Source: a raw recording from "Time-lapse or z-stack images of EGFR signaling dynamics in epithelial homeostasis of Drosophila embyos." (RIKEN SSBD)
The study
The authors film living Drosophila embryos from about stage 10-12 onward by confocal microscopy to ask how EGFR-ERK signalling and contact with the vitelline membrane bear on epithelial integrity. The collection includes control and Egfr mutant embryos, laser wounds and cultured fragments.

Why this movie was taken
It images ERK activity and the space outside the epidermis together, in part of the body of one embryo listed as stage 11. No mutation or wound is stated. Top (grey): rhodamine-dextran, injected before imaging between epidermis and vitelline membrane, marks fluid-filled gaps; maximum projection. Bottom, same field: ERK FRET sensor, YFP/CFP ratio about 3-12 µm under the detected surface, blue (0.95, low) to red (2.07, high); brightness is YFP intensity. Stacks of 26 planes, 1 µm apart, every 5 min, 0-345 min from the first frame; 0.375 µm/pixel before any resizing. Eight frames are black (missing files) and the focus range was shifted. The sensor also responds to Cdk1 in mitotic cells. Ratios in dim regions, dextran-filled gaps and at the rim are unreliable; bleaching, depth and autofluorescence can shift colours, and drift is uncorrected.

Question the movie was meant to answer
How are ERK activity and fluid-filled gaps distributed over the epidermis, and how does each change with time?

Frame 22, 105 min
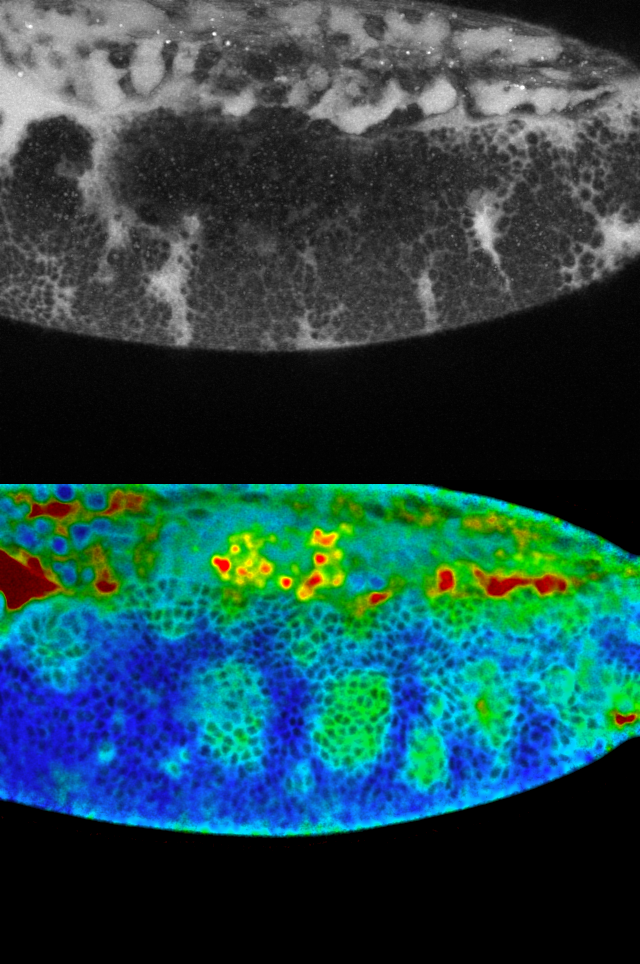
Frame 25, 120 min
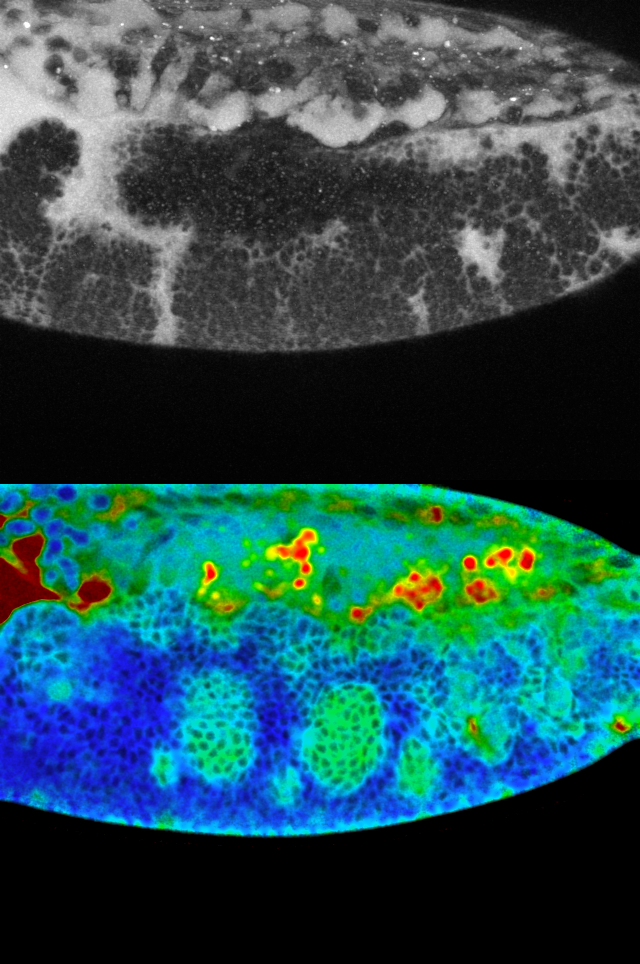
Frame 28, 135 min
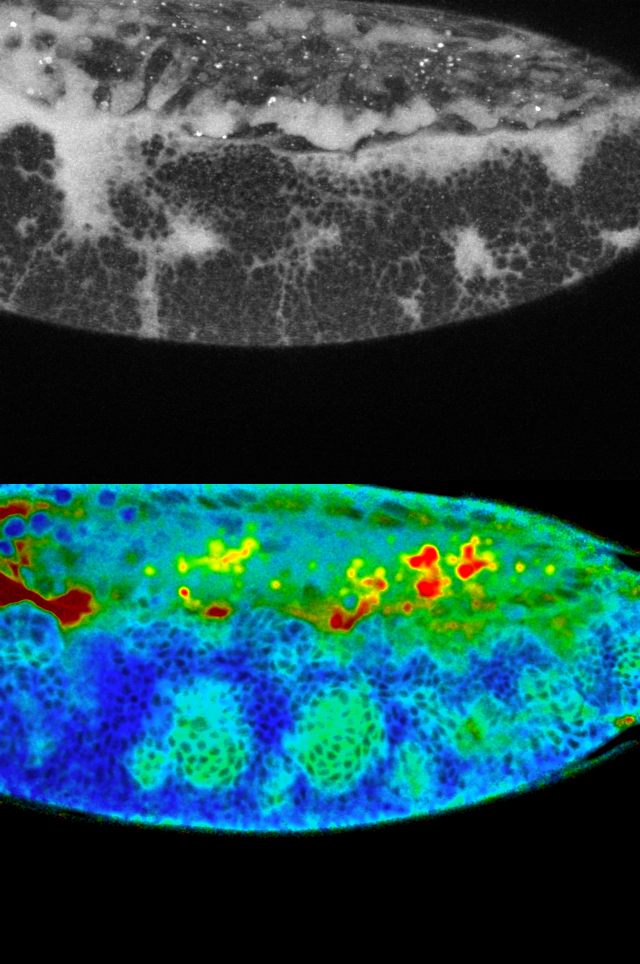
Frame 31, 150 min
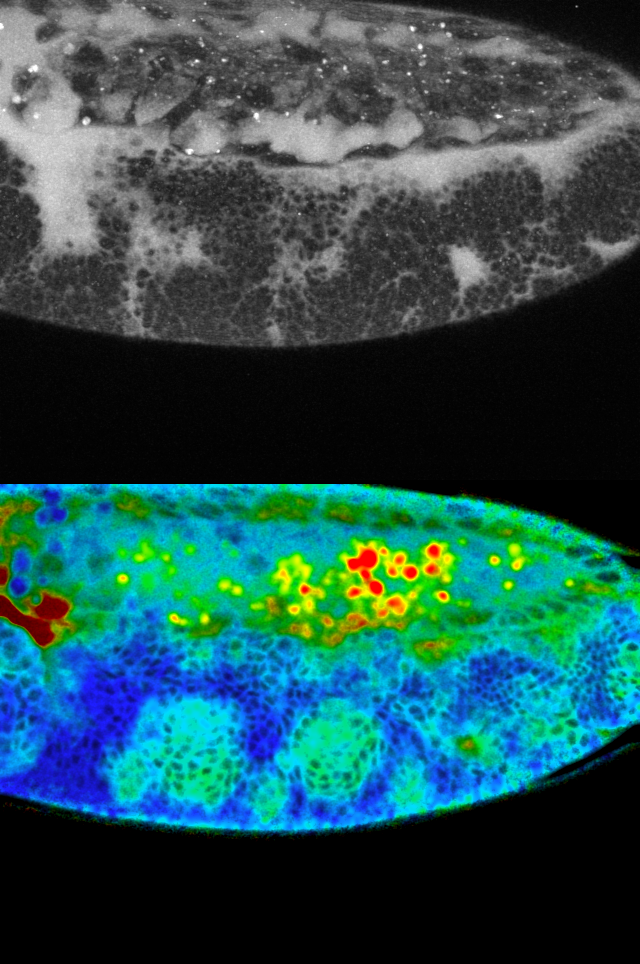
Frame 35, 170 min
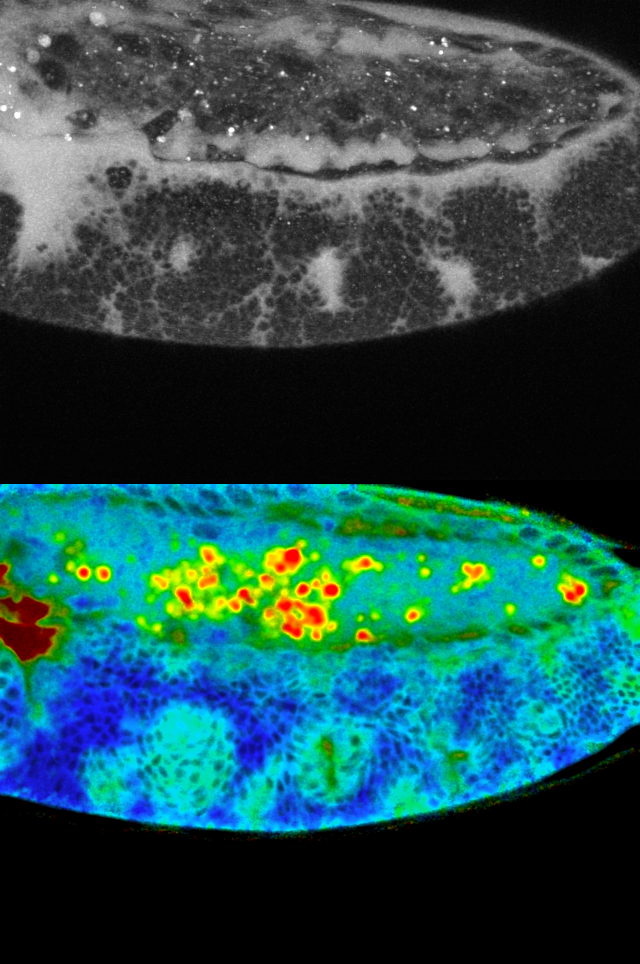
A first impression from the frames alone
A thin scalloped ribbon of tissue separates two fluid strips along the epidermal edge. Seen: a narrow dextran-excluding ribbon runs for several segments parallel to the epidermal edge, with fluid on both sides. Its edge is scalloped at repeated intervals at 165-215 min; at its end far from the tip it curls into a hook or loop of rounded profiles, with a fine straight line leading away at 185-195 min. It thins and breaks into islands at 225-245 min as retraction proceeds. The notes do not explain it. Known: amnioserosa cells interact closely with the germ band and extend lamellae over it during retraction. Inferred: it may be a peripheral amnioserosa fold or overlapping lamella touching the membrane, with scallops at attachment points, released as the germ band pulls away.

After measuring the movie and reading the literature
Beaded tissue rim along the amnioserosa's edge
In two of two fly embryos filmed while the body shortens, a narrow beaded strip of tissue along the border between skin and amnioserosa keeps out dye that fills the space on both sides, probably because it touches the eggshell; in the one embryo tracked, the beads slid along with the skin.

Two tests that would settle this, a cross-section and an amnioserosa or membrane marker, cannot be run on these projections. Contact with the eggshell and cell identity are therefore inferred.

What is seen: during germ-band retraction dextran lies in two strips along the border of lower-limb epidermis and amnioserosa, with a dark ribbon about 4 µm wide between them, unbroken for 113-142 µm at 165-200 min. Its contrast (0.53-0.58 in 4 of 4 frames) is about twice that of the same trace in epidermis (0.25-0.32 in 16 of 16 frames) and reaches that level by 230-235 min as the ribbon breaks into islands. At 105 min the trace does not detect it.

The ribbon is beaded. Median spacing is 19.5 µm (20 intervals, 5 frames), not the segment spacing of mostly 28-33 µm, but strict regularity is not shown. The beads are physical: profiles of successive frames match above a reversed-profile null in 9 of 9 pairs, narrowly in 2. Their movement agrees with adjacent epidermis within 1.0 µm in 7 of 9 pairs, and differs by 1.2 and 2.7 µm in two. Central amnioserosa/yolk texture moves faster in 4 of 5 pairs. Beads travel about 24 µm while the outline stays within 8 px laterally. In this embryo, then, scallops are not fixed attachment points, and a yolk surface is unlikely.

Could the imaging have made it? A maximum projection cannot turn imaged fluid dark, but it hides depth: fluid below the stack, scattered light or a thin film would be missed, so "touching" is not proved. Stack-top clipping is probable in the dark oval before about 140 min and could affect early frames; later the epidermis beside the ribbon shows dextran texture. Display gamma affects grey ratios. Averaged profiles use only columns where the ribbon passed a contrast threshold, so they describe it where present.

A similar scalloped ribbon appears in the other embryo, in 7 of 8 frames measured, on the tail limb. The lower-limb ribbon was not resolved there. The upper-limb ribbon in the main movie was judged by eye.

Best explanation: a raised marginal row of cells, more likely peripheral amnioserosa (0.55) than leading-edge epidermis (0.25); co-movement with epidermis fits both. The first reader was right about the structure and plausibly about the tissue; attachment points are contradicted, and fold, lamella and release are untested.

The source paper (PMC10108703) has no passage found on this. Nearest is PMC11234378: stage 10-11 amnioserosa touching the eggshell between two germband indentations. What remains new is the retraction-stage narrowing to a beaded, moving rim with an inner trench: a modest extension, in two embryos, with no demonstrated function.

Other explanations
1. Leading-edge epidermal row (~0.25). For: co-movement with epidermis; ribbon colour is closer to the epidermal side. Against: bead spacing of several epidermal cell widths (general knowledge); no row of small nuclei seen under it (by eye, layer only 3-12 µm deep). Not excluded.
2. Amnioserosa fold or lamella (~0.1). For: the amnioserosa is known to fold over the tail end with lamellipodia. Against: imaged fluid beneath a sheet would show bright in a maximum projection; scattering or a gap below the stack weakens this. Needs cross-sections.
3. Scallops fixed to the vitelline membrane: contradicted for this embryo. Beads shift about 24 µm (65 px, summed lags 175-215 min), while the outline stays within -6 to +8 px laterally; the outline match recovered imposed shifts of 20-65 px. Lower-limb movement falls to <=0.8 µm per 5 min laterally after 285 min, as expected of retraction rather than stage drift. The anchor to the membrane was not imaged directly.
4. Yolk surface (~0.03): interior texture moves faster in 4 of 5 pairs, equal in the fifth.
5. Projection or stack-top clipping (~0.07): see full report.

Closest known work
NEAREST: PMC11234378 (opened). At stage 10-11 the germband is indented on both sides of the amnioserosa with gaps under the eggshell, and the amnioserosa between touches the shell (11 embryos); its spindle cells bulge at the nucleus. Same: outer groove and shell contact at this border. Left as new: the later stage (retraction), the inner fluid trench that leaves a narrow rim, its beads, sliding with the epidermis, and piecewise loss.
PMC9574642 (opened): review; peripheral amnioserosa cells adhere to the epidermal edge; amnioserosa folds over the tail as the dorsal bridge. Differs: no perivitelline fluid or rim in passages read.
PMC9148979 (opened): amnioserosa-epidermis tension in dorsal closure; later stage, no rim in passages read.
PMC10108703 (opened): source, above.
PMC3208594 (abstract only): antibody access to cadherin in dorsal closure; different question.

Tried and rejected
Segmental scallops: rejected (median 19.5 vs mostly 28-33 µm). Regular periodicity: not established against phase-randomised surrogates. Fixed membrane anchors: contradicted in the one embryo tracked. Stage drift: outline test and end of movement after 285 min speak against it; top-right outline does shift vertically by 3-9 px, so slight change of the outline is not excluded. Upper-right-limb flow was mostly near zero and was discarded because a fixed outline lies in the box. The tracer missed the ribbon at 105 min and from 230 min. Recoil not testable (5 min sampling, no cut). Sealing not testable, as both strips already hold dextran. Ten searches used; one returned only irrelevant papers, and classic germ-band retraction papers were not found, so absence in print is weakly tested.

